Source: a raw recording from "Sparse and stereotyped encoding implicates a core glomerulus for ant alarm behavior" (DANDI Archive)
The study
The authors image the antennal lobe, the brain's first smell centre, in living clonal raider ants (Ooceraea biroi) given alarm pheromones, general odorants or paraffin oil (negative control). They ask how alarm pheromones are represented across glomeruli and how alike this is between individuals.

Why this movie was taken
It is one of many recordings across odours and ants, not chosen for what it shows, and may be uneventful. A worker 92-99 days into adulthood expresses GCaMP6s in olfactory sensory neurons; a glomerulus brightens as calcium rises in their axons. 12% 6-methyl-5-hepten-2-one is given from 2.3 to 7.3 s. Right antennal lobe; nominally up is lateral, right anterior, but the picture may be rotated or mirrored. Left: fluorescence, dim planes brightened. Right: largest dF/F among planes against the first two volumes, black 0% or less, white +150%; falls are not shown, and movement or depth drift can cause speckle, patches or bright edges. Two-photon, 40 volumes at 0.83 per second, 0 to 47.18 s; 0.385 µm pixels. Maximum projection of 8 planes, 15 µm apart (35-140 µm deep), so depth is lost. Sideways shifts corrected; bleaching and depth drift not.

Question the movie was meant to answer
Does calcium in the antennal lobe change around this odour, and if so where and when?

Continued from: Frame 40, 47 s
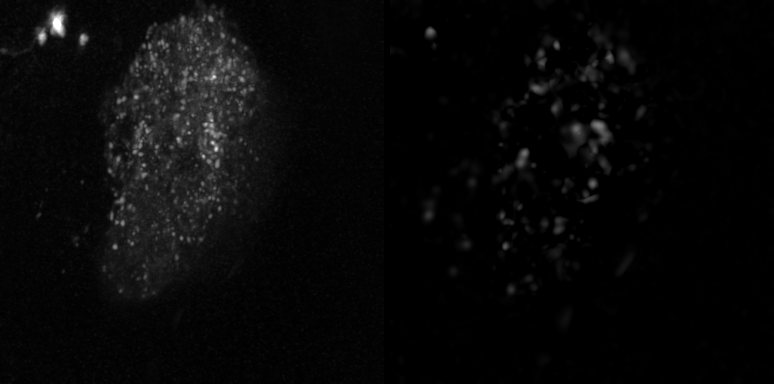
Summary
Olfactory sensory neurons carry odour signals from the antenna into glomeruli of the antennal lobe. GCaMP6s in their axons reports calcium entering as they fire, and so the lobe's input rather than its output. The lobe looked quiet at 0 s, although that volume is part of the baseline. At about 2.4 s, widespread signal appeared, probably mostly from movement. By 5 s one small region at the posterior margin, near the lateral end, passed +150%, and by 6 s it had about doubled in raw fluorescence while the lobe as a whole scarcely changed. It held to 8 s, which best supports sensory input from one or a few receptor types. It then weakened in steps that coincided with depth shifts, was above +150% again at 16 s and vanished at 17 s. Later returns, to 47 s, had the elongated shape of the 2.4 s movement signal and lacked the response's medial arm, so they mostly reflect the brain shifting in depth. Two mid-lobe patches became prominent later and were still present at the end.

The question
Yes, with limits. Calcium very probably rose in sensory axons of one small posterior-margin region, perhaps one or two glomeruli, during the odour. The frames from 5 to 8 s show this best: the rise is focal, stays in place, appears in raw fluorescence and far exceeds what movement gave there at 2.4 s. The corresponding place also brightened in a second recording of this ant with the same ketone, from about 5 s, and from about 6 s with 4-methyl-3-hexanol, so it is repeatable and not unique to the ketone. So few responding sites fit the sparse alarm-pheromone responses reported in this species (PMC11265976). The onset is uncertain by a volume or so because movement coincides with the odour command, the display ceiling hides the peak, and depth shifts from about 10 s obscure the decline, which was probably nearly complete by 23 to 29 s. Weaker responses elsewhere cannot be excluded. Without a paraffin oil comparison, the ketone cannot be shown to be the cause.

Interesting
1. The strong site has a medial arm curving around a dark core (6, 7, 16 s). This could be two responsive glomeruli beside an unresponsive or suppressed one, or one irregular glomerulus. The arm recurs in this ant's second ketone recording, so its presence is fairly sure, its meaning not. Finer depth sampling, signed dF/F and a glomerular label would separate these.

2. The strong site is above +150% at 16 s, about 8 s after odour offset, and more than twice as bright as movement made it at 2.4 s. Lingering ketone, continued firing or slow calcium clearance could sustain it. I am fairly sure that calcium outlasted the pulse, but not of its exact duration. Measuring odour at the antenna, varying pulse length and imaging with a calcium-insensitive reference fluorophore would test this.

3. The anterior mid-lobe patch is rounded at 16 s and still there at 31 and 47 s, long after the pulse. Lasting patches also appear nearby in this ant's second ketone recording and in roughly the same part of the lobe in two other ants given the ketone, with variable onset. It could reflect slow, lasting input or altered presynaptic modulation, but bright puncta lie there and drift could displace them. Confidence is low to moderate. Repeated ketone, oil and no-stimulus trials with depth correction would show whether it follows odour.

